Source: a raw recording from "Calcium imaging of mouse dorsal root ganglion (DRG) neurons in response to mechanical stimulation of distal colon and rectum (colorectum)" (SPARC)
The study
The authors remove mouse colorectum with its spinal nerves and dorsal root ganglia (DRGs) still attached, stimulate the colorectum mechanically and then chemically, and image whole ganglia to find which sensory neurons respond and where they lie.

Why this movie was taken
It is one of many recordings across ganglia, mice and stimuli. It shows a live L6 DRG from a female mouse (18.5 weeks, zymosan group). VGLUT2 sensory neurons express GCaMP6f (brighter when calcium rises); widefield. The stimulus, read from the file name, is probably graded colorectal distension (15 to 60 mmHg); onset times are not recorded. "Lyr2" may mean a second focal layer (unsure). Top: fluorescence as deposited, reduced in size. Bottom: same field, aligned, each spot's rise over its baseline relative to its surroundings (black none, white 4%), lightly smoothed; it hides field-wide changes, and movement, focus shifts or debris can light it up. One frame in 12 of 2100 is kept: 175 frames, about 35 s (timed from this mouse's other recordings), so brief events can be missed. Scale unknown. Few of a ganglion's neurons serve the colon.

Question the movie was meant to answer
Do any neurons in this ganglion change calcium during the recording, and if so which, when and for how long?

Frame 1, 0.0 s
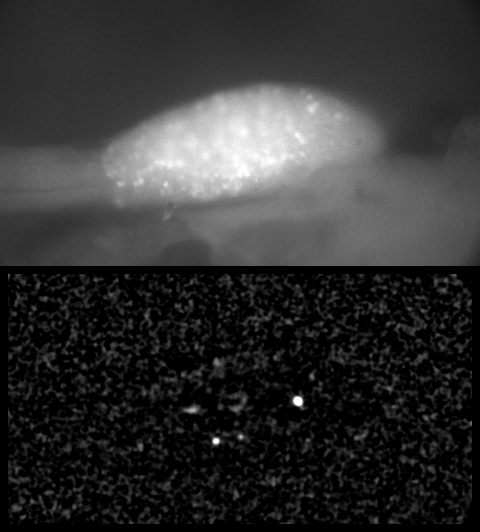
This L6 dorsal root ganglion houses the cell bodies of sensory neurons whose single axons split, one branch running out to peripheral tissue such as the colorectum and the other into the spinal cord. When the gut wall stretches, mechanically gated channels in the endings of colonic afferents depolarise them. Spikes travel past the ganglion and can invade the soma, where voltage-gated calcium channels open and GCaMP6f brightens, so a soma's signal is an indirect record of its firing. Distension, if that is the stimulus, should recruit only a scattered few cells, since most neurons here serve other targets.

The ganglion is densely packed with GCaMP-expressing somata, but their resting brightness mixes expression level, depth and calcium, so bright cells are not necessarily active. Against that background, two compact, soma-like spots already stand above their own baselines: the stronger in the bright cell cluster toward one end, the other near the lower margin with a fainter neighbour. These neurons probably hold raised calcium as the recording opens, from spontaneous firing or an earlier stimulus; with onset unknown, neither can be tied to distension. The streak and partial ring nearby look less like whole somata and could be slight movement or focus change. Whether the spots decay will help decide.

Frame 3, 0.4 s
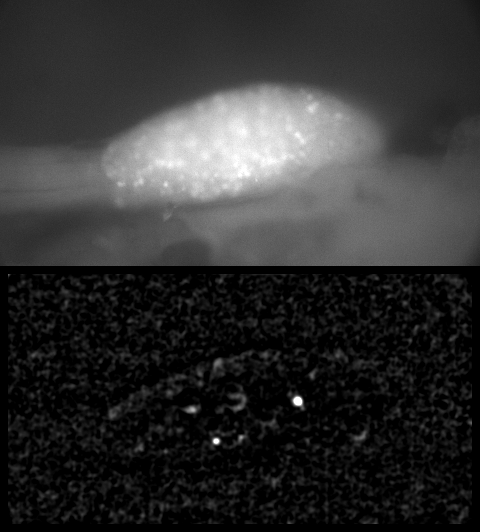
The same two neurons still hold their calcium above baseline, and no further cell has joined them. Their fluorescence stays flat over 0.4 s, about 12% above baseline in the stronger cell and about 5% in the lower one. That fits somata topped up by continued firing, or ones whose calcium is being cleared slowly. In neuronal somata generally, pumps and mitochondria can take seconds to remove a load after a burst, so this interval is too short to tell the two apart.

The ganglion itself does not move between these frames. The faint rim along its upper margin and the sharper arcs inside appear only because random flicker is lower than in the first frame, so they report neither new movement nor recruitment. The streak and partial ring keep their shape and place, as fixed marks in the optics would; dust is more likely than cells.

The faint neighbour of the lower cell stays compact and separate from the weak arcs around it. It therefore remains a plausible third active soma, with a much smaller rise, and whether it decays on its own will be the test.

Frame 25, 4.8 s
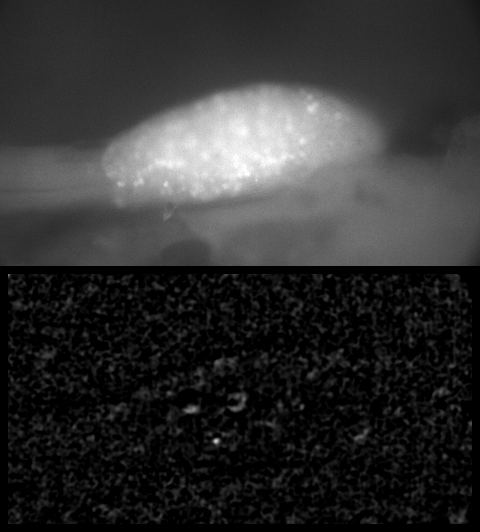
Both neurons now lose their calcium signal, and the lower cell's faint neighbour falls with them. The stronger cell decays in stages: about 12% above baseline for the first second, 6 to 7% from about 1.6 to 3.4 s, then down to about 1% by 4.8 s. A drop, a shoulder and a final fall suggest that firing slowed before it stopped, after which membrane and ER pumps, helped by mitochondria, cleared the calcium. The lower cell holds about 5% until roughly 3.4 s and still keeps half of it at 4.8 s, so it either fires longer or clears more slowly.

The neighbour falls from about 1.5% to 0.5% between 3.4 and 4.6 s. The ganglion stays still throughout, so displacement cannot explain any of these falls, and the neighbour is now better read as an active soma. The streak and partial ring persist unchanged, as fixed marks rather than cells.

The final declines of all three cells begin close together near 3.4 s. A shared drive may have ended, but with unknown onsets and single declines this could be coincidence.

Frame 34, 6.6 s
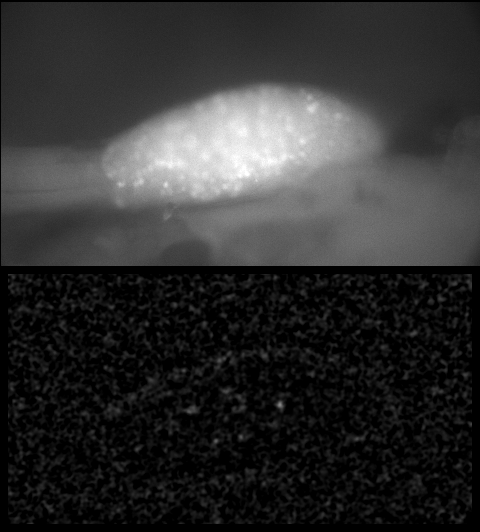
A third neuron, in the interior of the ganglion, now probably raises its calcium as the first two go quiet. It starts to rise by about 4.4 to 5.0 s and reaches roughly 2% above baseline by 5.4 to 6.2 s, well below the first cells. The ganglion keeps still until 6.2 s, so movement cannot have produced this rise, although a local focus change remains possible. A short run of spikes reaching the soma would explain it. Staggered activity in separate cells could reflect spontaneous firing or different thresholds, and this movie cannot yet separate them.

The lower cell loses most of its remaining signal, from about 2.6% to just over 1%, consistent with continued calcium clearance.

The ganglion then moves for the first time. Between 6.2 and 6.6 s it leaves its opening position by roughly a third of a soma's width and stays there, as if its nerve or the attached tissue had been pulled. The streak and ring fade at that moment because the tissue slides relative to fixed marks in the optics, so their loss says nothing about neurons.

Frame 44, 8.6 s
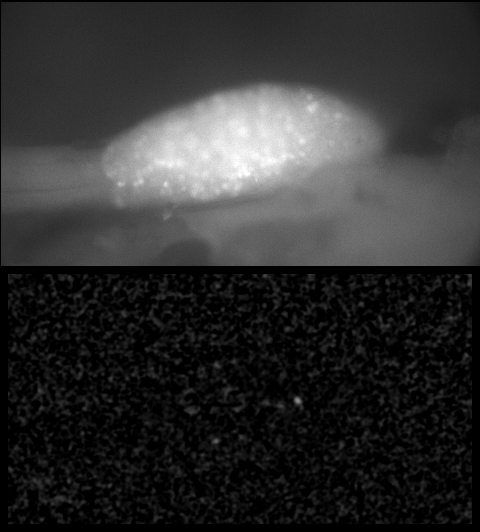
The strong neuron from the start of the recording fires again at 8.4 to 8.6 s, after more than 3 s of quiet. The new spot sits on exactly the same soma, which climbs from baseline at 8.2 s to nearly 3% above it at 8.6 s, about a quarter of its opening level. A short spike burst could do this, since calcium entry and GCaMP6f brightening take a fraction of a second or less. The ganglion has held its displaced position without further movement since 6.6 s, so a passing shift does not explain it. If the gut is being stretched during this hold, the cell answers about 2 s after the pull began, which is late for a simple response to its onset.

The third neuron, a separate soma nearby, eases from about 2% to just over 1% between 7.0 and 7.6 s and keeps that residue. A rise and slow fall lasting a few seconds supports a modest calcium transient.

The lower cell fluctuates around 1% above baseline. It has not fully cleared, but nothing here establishes renewed firing.

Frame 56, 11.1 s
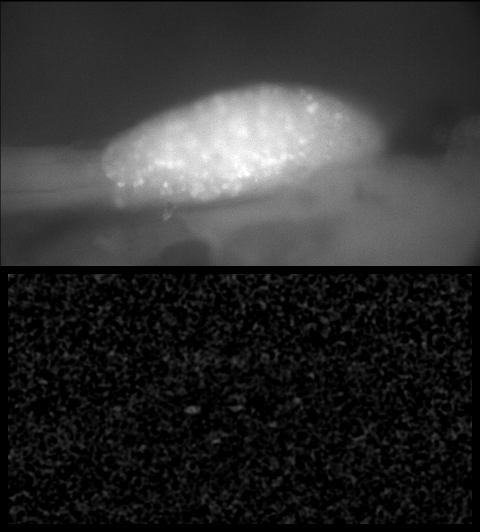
The strong neuron fires in a second, larger bout, then quiets. Its signal falls to about 1% by 9.1 s, climbs again from 9.7 s, peaks near 4 to 5% at 10.3 s and is back to about 1% by 11.1 s. The soma stays in place and the ganglion is steady from 8.6 to 10.9 s, so this is renewed calcium entry rather than movement. The fast fall between the bouts is also credible for this cell type: in a similar intact DRG preparation, GCaMP6f separated spikes arriving at up to 4 Hz (PMC6513768), so a brief load can clear in a fraction of a second. The slower decay at the start of the recording then points to firing that tapered off.

The third neuron's residue sinks further toward the background, completing its transient. The lower cell stays near 1% with small fluctuations, so I see no clear renewed firing there.

At 11.1 s the ganglion begins to slide back. The flattened patches that brighten inside it are fixed marks in the optics, not newly recruited somata.

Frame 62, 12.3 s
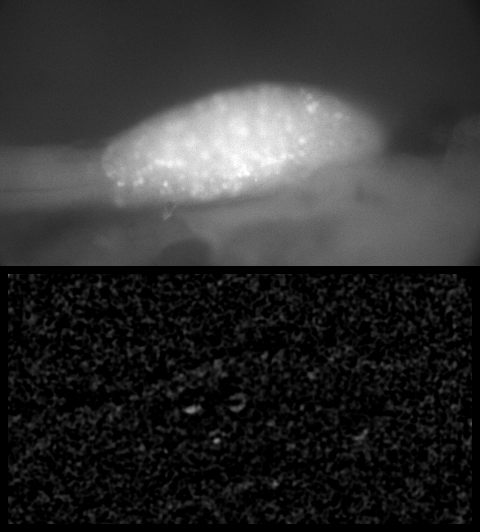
The ganglion returns to its opening position by 11.5 s, ending a pull that lasted about 4.8 s. That duration matters: in a closely similar preparation the colorectum was distended in 5 s steps of 15, 30, 45 and 60 mmHg (PMC6513768). The gut probably received its first step here and has just been released, tugging the ganglion through its nerve. The patch, the crescent and the streak return with the position, as they must if they are fixed marks that only show when the tissue sits there; they are not recruited neurons.

The lower neuron probably fires weakly again. The compact spot is centred on the same soma as at the start; its signal goes from about 1% to nearly 2% above baseline by 11.7 to 12.1 s. This rise coincides with the return, so movement could contribute. However, leaving the same position at 6.4 s did not change this cell's signal, which favours a small calcium rise.

The strong neuron is near baseline and the third is close to it, so the release itself recruits no clear response in either.

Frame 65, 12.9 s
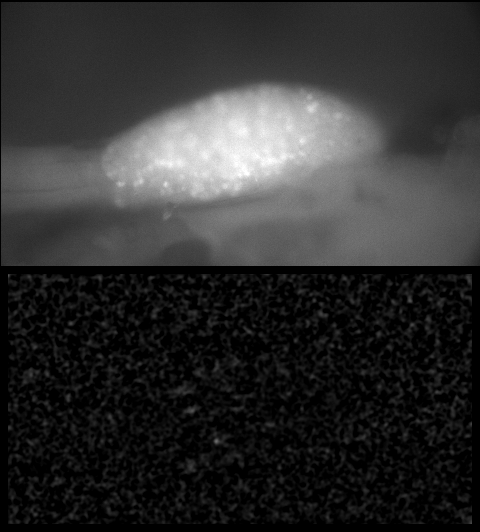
The ganglion is pulled away a second time, beginning at 12.7 s and well under way by 12.9 s. It does not settle: it leaves the opening position, which it had held for about 1.2 s, and moves back into the displaced state of 6.4 to 11 s. A second distension step would do this after a brief pause, though the movie carries no pressure record. The rim, the crescent and the streak vanish together because the tissue slides off the fixed marks that produce them, so their loss carries no information about calcium.

The lower neuron keeps its signal through this pull. It stays roughly 1.5 to 2% above baseline at 12.7 and 12.9 s while the ganglion shifts by about a third of a soma's width. A signal that survives displacement in one place is more likely to be calcium in a soma than a shifted edge, so a short spike burst followed by clearance remains the best reading.

The faint, diffuse patches at 12.9 s lack a soma's compact shape, and I see no convincing new recruitment as the pull begins.

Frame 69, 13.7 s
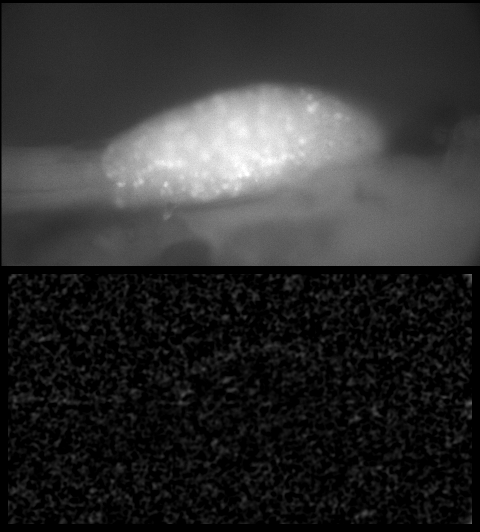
The lower neuron now runs down its calcium signal while the ganglion completes its second pull and is held there. The cell falls from about 1.6% above baseline at 12.9 s to roughly 1% by 13.1 to 13.7 s, and its compact spot sinks toward the background flicker. From its appearance near 11.7 s the small episode lasts about 2 s. That fits a short burst whose calcium is then pumped out or taken up by internal stores, although the signal is small and began during a movement.

The ganglion edges a little farther until 13.5 s and then stays put, now displaced by nearly half a soma's width from where it opened, more than in the first pull. A higher distension step could explain the larger shift.

No other neuron joins in. The strong neuron is silent, the third is near baseline, and the faint interior patches are irregular and barely exceed flicker. If the gut is being stretched harder, the first second of it recruits no clearly detectable cell here.

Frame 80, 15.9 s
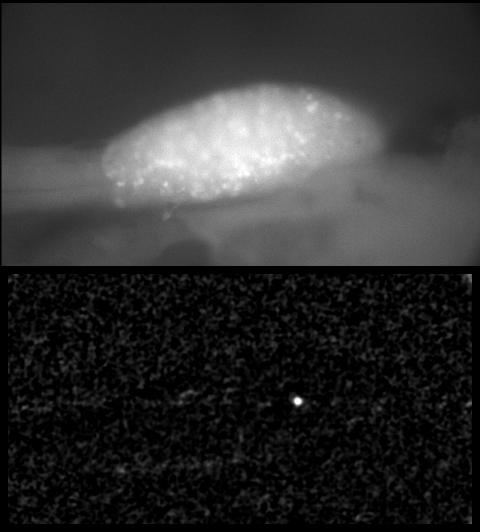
The strong neuron fires again, and far more strongly than at 8 to 11 s. It is at baseline at 14.9 s, about 3% above it at 15.1 s, 4 to 5% by 15.3 to 15.7 s and about 7% at 15.9 s, in the same soma that was bright at the start. GCaMP6f resolves single spikes in a similar preparation up to about 4 Hz and sums at higher rates (PMC6513768), so a climb lasting most of a second suggests a spike train admitting calcium faster than the soma can clear it.

The ganglion has been steady since 13.5 s, held in its second displaced position, so the rise is not a movement artefact. The arcs inside the ganglion and the band along its lower margin reflect that held position, not cells.

Its neighbours stay quiet, so the drive is selective, as expected for a single afferent. The burst starts about 2.3 s after the second pull began, not with it. A slowly building stretch response is possible, but this cell was also active before the first pull, so ongoing discharge fits at least as well.

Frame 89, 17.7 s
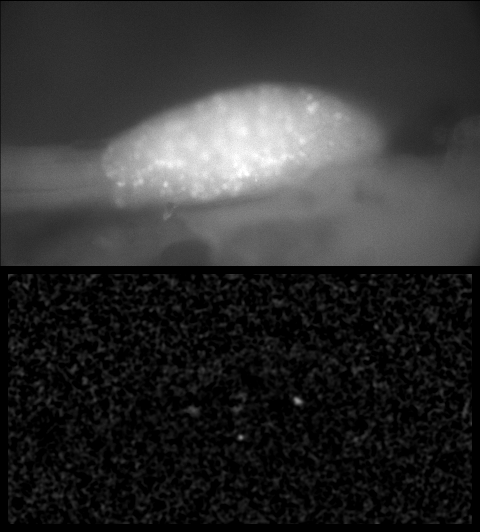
The strong neuron stops or slows its firing, then fires a second, smaller burst. Its signal falls from about 7% above baseline at 15.9 s to 2% by 16.7 to 16.9 s, as expected if calcium removal by pumps and stores outpaces entry. It then recovers to 3% at 17.1 s, peaks near 4.5% at 17.3 s and eases to about 2% by 17.7 s. The ganglion barely moves before 17.5 s, so both the dip and the second peak are calcium. Intermittent bursting fits this cell better than sustained firing; it also fired two bouts at 8 to 11 s.

The lower neuron's small neighbour becomes active as well. The spot lies on the same soma that was faintly bright at the opening, not on the lower cell itself. It starts to rise near 15.7 to 16.1 s and holds at 1.5 to 2% above baseline to 17.7 s.

At 17.7 s the ganglion slips back most of the way toward its opening position, ending a second hold of about 4.8 s. The diffuse interior patches that appear with this release are fixed optical marks, not recruitment.

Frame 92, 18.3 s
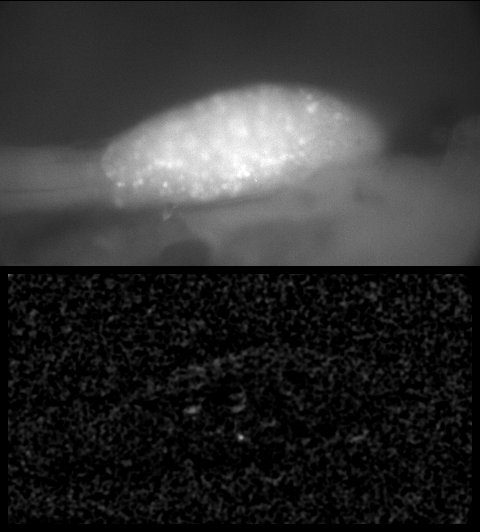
The strong neuron ends its second burst and clears its calcium: it falls from about 2% above baseline at 17.7 s to less than 1% by 18.1 s and is near baseline at 18.3 s. Firing has probably stopped, letting pumps and internal stores outpace entry. The second pull was released at 17.7 s, so the cell goes quiet as tension on the gut and nerve probably falls. However, its signal had peaked at 17.3 s, before the release, so the decline is not simply caused by it.

The ganglion now rests, without further movement, close to but not exactly at its opening position. The rim, flattened patch, crescent and streak are visible again for the same reason as near 12 s: the tissue has come back to where the fixed optical marks show. They are not neurons responding together.

The lower neuron's small neighbour stays compact at about 1.5 to 2%. Its signal predates the release and survives it unchanged, which strengthens the reading of raised calcium over a shifted bright cell.

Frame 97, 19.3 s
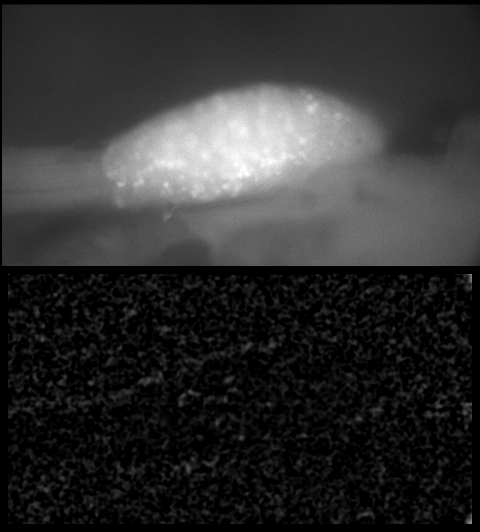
The lower neuron's small neighbour runs down its signal, and the ganglion is pulled a third time at 19.3 s. The neighbour is still about 1.6 to 2% above baseline at 18.3 to 18.5 s and declines to roughly 1 to 1.4% by 18.9 to 19.1 s, before the ganglion moves. That timing favours calcium clearance after a modest burst that kept the cell raised for nearly 3 s. A residue of about half its peak remains, so clearance is not complete.

The third pull is the largest so far. Within one sampled interval the ganglion jumps to more than half a soma's width from its opening position, and new thin edges appear along its tapered end, the attached nerve and around fixed marks inside it. It had rested for about 1.5 s beforehand, much as before the second pull. Three pulls starting about 6.4 s apart look like a timed stimulus, probably successive distension steps.

The strong neuron stays quiet, and no new cell is convincingly recruited as the pull begins.

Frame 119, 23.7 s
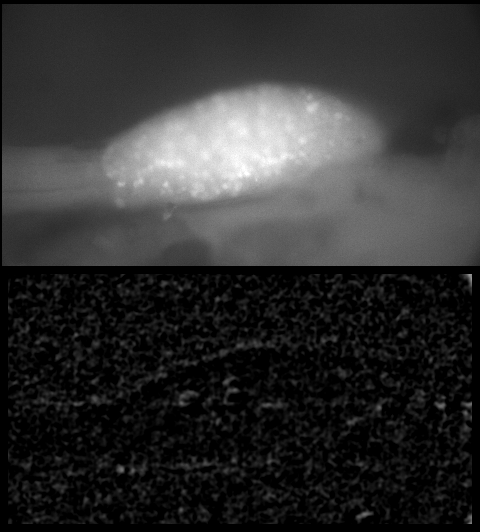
The ganglion is held in its third displaced position for the whole interval, and no neuron raises its calcium. By 20.1 s its upper and lower margins are outlined and open crescents stand inside it, and this pattern barely changes through 23.7 s. The outlines mark shifted tissue edges, and the crescents are probably fixed optical marks against which the tissue has moved; calcium would fill a soma rather than leave an open arc. The hold resembles the two earlier ones, each close to 4.8 s, so sustained tension from a distended gut, passed through the nerve, is the likely cause.

The strong neuron is silent. That is informative: if this is a third, higher pressure step, a distension-sensitive afferent should respond, yet the cell that fired during the first two holds does not. The lower neuron's neighbour fades slowly toward baseline.

One compact spot, on a small bright soma near the nerve end, is clear throughout. It brightened in both earlier holds too, less strongly when the shift was smaller, so a bright cell displaced from its baseline position explains it better than sustained firing.

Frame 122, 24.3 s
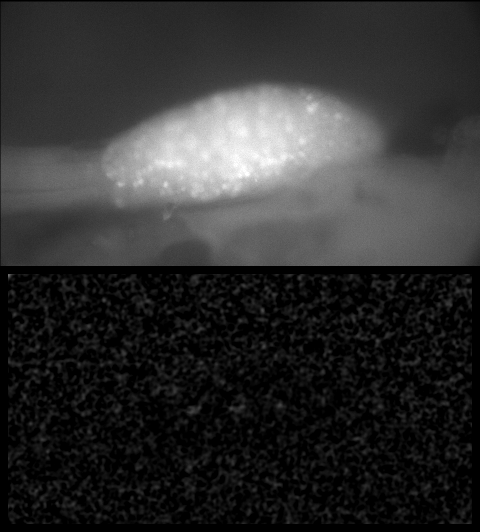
The ganglion is released from its third displaced position within about half a second, and no neuron shows a convincing calcium change as it returns. It starts back at 24.1 s and by 24.3 s has almost reached the resting position it held before this pull. The hold therefore lasted about 4.8 s, the same as the first two, which fits the end of another distension step.

The compact spot on the small soma near the nerve end fades on the same schedule, with only a trace at 24.1 s. It has now followed displacement in each hold and release, so it is a shifted bright cell rather than a firing one.

Faint patches at 24.3 s lie where fixed optical marks appeared in the earlier releases, so they show that the tissue is back near its resting position, not that it overshot or that cells were recruited. The strong neuron stays quiet. An off-response to falling pressure, had one occurred in a bright superficial cell, should have stood out against this clean background, and none does.

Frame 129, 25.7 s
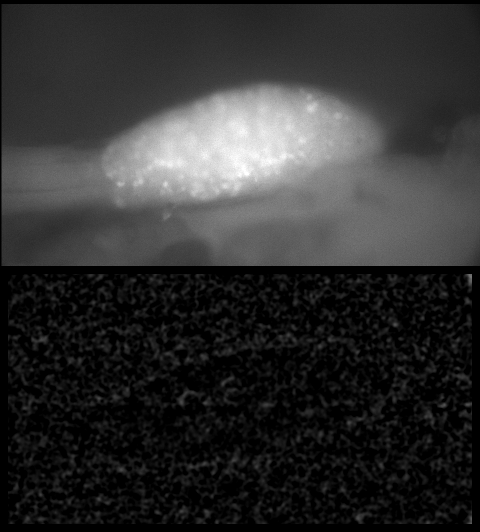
The ganglion rests near its opening position for about a second, then is pulled a fourth time at 25.7 s, and no neuron shows a convincing calcium rise. From 24.5 to 25.5 s it does not move, and the flattened patch and partial ring visible then are the fixed optical marks that show whenever it rests here. At 25.7 s thin arcs trace the opposite sides of those marks because the tissue has jumped again. Calcium fills the cytoplasm of a soma and would not switch sides.

This pull reaches about the same distance as the third. It starts about 6.4 s after the third began, the same spacing as between the earlier ones. Four evenly timed pulls, the first three growing and the last two similar, match a series of four distension steps far better than random gut contraction or handling, though no pressure record confirms it.

The strong neuron remains quiet as the pull begins, as do the lower neuron and its neighbour.

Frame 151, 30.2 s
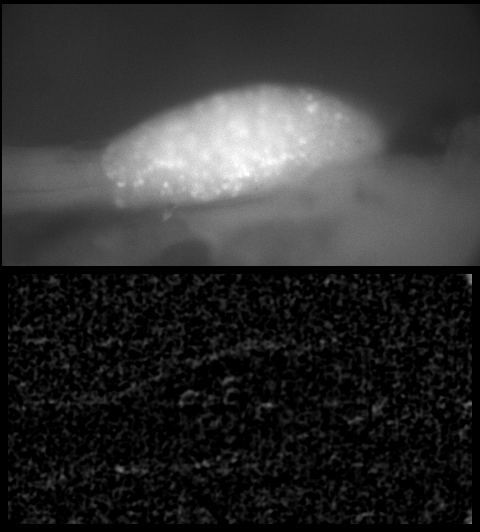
The ganglion is held in its fourth displaced position, much the same as from about 19 to 24 s, and no neuron shows a convincing calcium rise. The upper rim and interior crescents are already present at 25.9 s and persist to 30.2 s. The crescents never fill in, as calcium spreading through a soma would make them do, which fits fixed optical marks rather than cells. The small bright soma near the nerve end regains its compact spot with the pull, as it did before, and is again a displaced bright cell.

If the four pulls are the steps of a graded distension, this is the highest pressure, and it is where both classes of muscular afferent should fire: in a similar preparation low-threshold cells answered every step and high-threshold cells the noxious ones (PMC6513768). None of the cells that were active earlier does so. The visible somata therefore either do not serve the stretched segment, have stopped responding, or lie out of focus; weak or single-spike responses could also be missed between sampled frames or beneath displaced edges.

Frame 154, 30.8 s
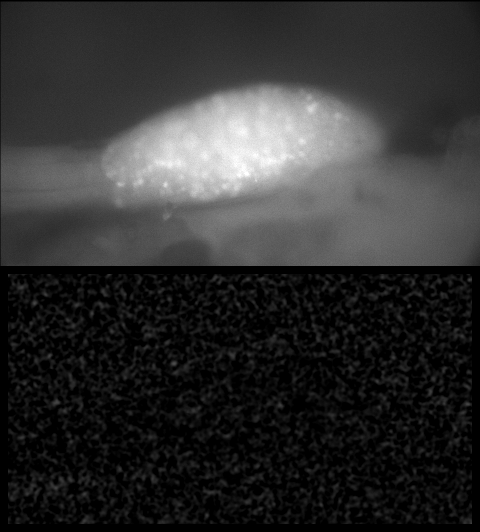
The ganglion is released from its fourth displacement, and no neuron shows a convincing calcium rise as it returns. It starts back at about 30.6 s and by 30.8 s is close to its resting position, so the rim and crescents disappear and the small soma near the nerve end loses its spot in the same step. With the edges gone, the strong neuron is confirmed quiet.

This completes a regular series: four holds of about 4.8 s, starting near 6.4, 12.8, 19.3 and 25.7 s, with rests of about 1.5 s between them. The displacement grows over the first three and then levels off. In a closely similar preparation the gut was distended in four 5 s steps (PMC6513768), so graded distension pulling on the nerve is by far the likeliest source; rhythmic gut contraction or pulsing perfusion would be unlikely to give flat holds of one length.

A faint dot at 30.6 and 30.8 s lies at or just outside the ganglion's upper margin and barely exceeds the flicker, so I would not call it a responding soma.

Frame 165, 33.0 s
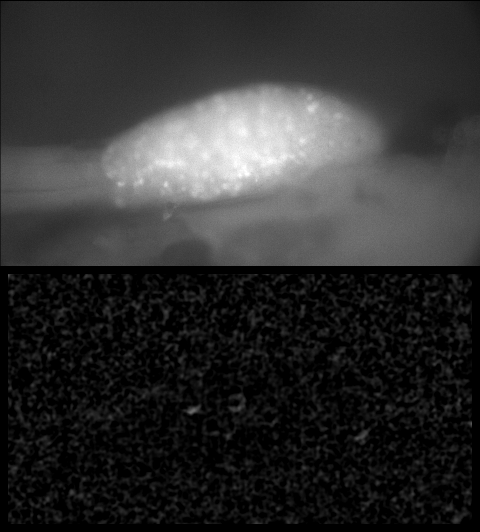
The ganglion rests after its fourth release, with no further movement from 31.0 s, and no neuron shows a secure calcium rise. It has come back to the position it took after the second and third pulls, slightly short of where it opened, as if the tissue or nerve had crept a little under repeated tension. The flattened patch and partial ring visible throughout are the fixed optical marks that show whenever the ganglion lies here. They never fill in, and sustained firing in two cells is not needed to explain them.

No fifth pull comes: about 7 s after the fourth began the ganglion is still at rest, so the timed series has probably ended with its fourth step.

The strong neuron, the lower neuron and its neighbour are all near baseline. A small soma between the lower neuron and its neighbour begins to show a trace by 32.8 to 33.0 s, less than 1% above its earlier level and close to the noise, so it cannot yet be called active.

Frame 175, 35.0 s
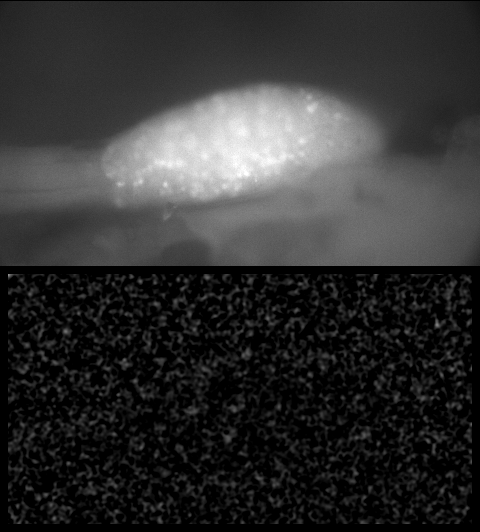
The recording ends with one small soma raising its calcium while the ganglion lies almost still. The cell sits between the lower neuron and its neighbour. It is barely traceable at 33.0 s, a compact spot by 33.8 to 34.0 s and about 2% above its earlier level from 34.4 to 34.8 s. The ganglion has not been pulled since its release at 30.6 to 30.8 s, and only a tiny sideways drift appears at 34.6 s, after the rise began. A few spikes admitting calcium are therefore more likely than a shifted bright cell. The stronger flicker in the last frame dims the spot's appearance, but its fluorescence is still raised, so this is not clearance.

The third neuron's site also brightens by about 1%, too weak to call. The flattened patch and partial ring remain as fixed optical marks.

Over the whole movie the clearest activity is the strong neuron's repeated bursting and the lower neuron's opening discharge; the neighbour's rise near 16 to 19 s and this late one are smaller but credible. This last rise starts more than 2 s after the fourth pull ended, so it is not locked to that pull.

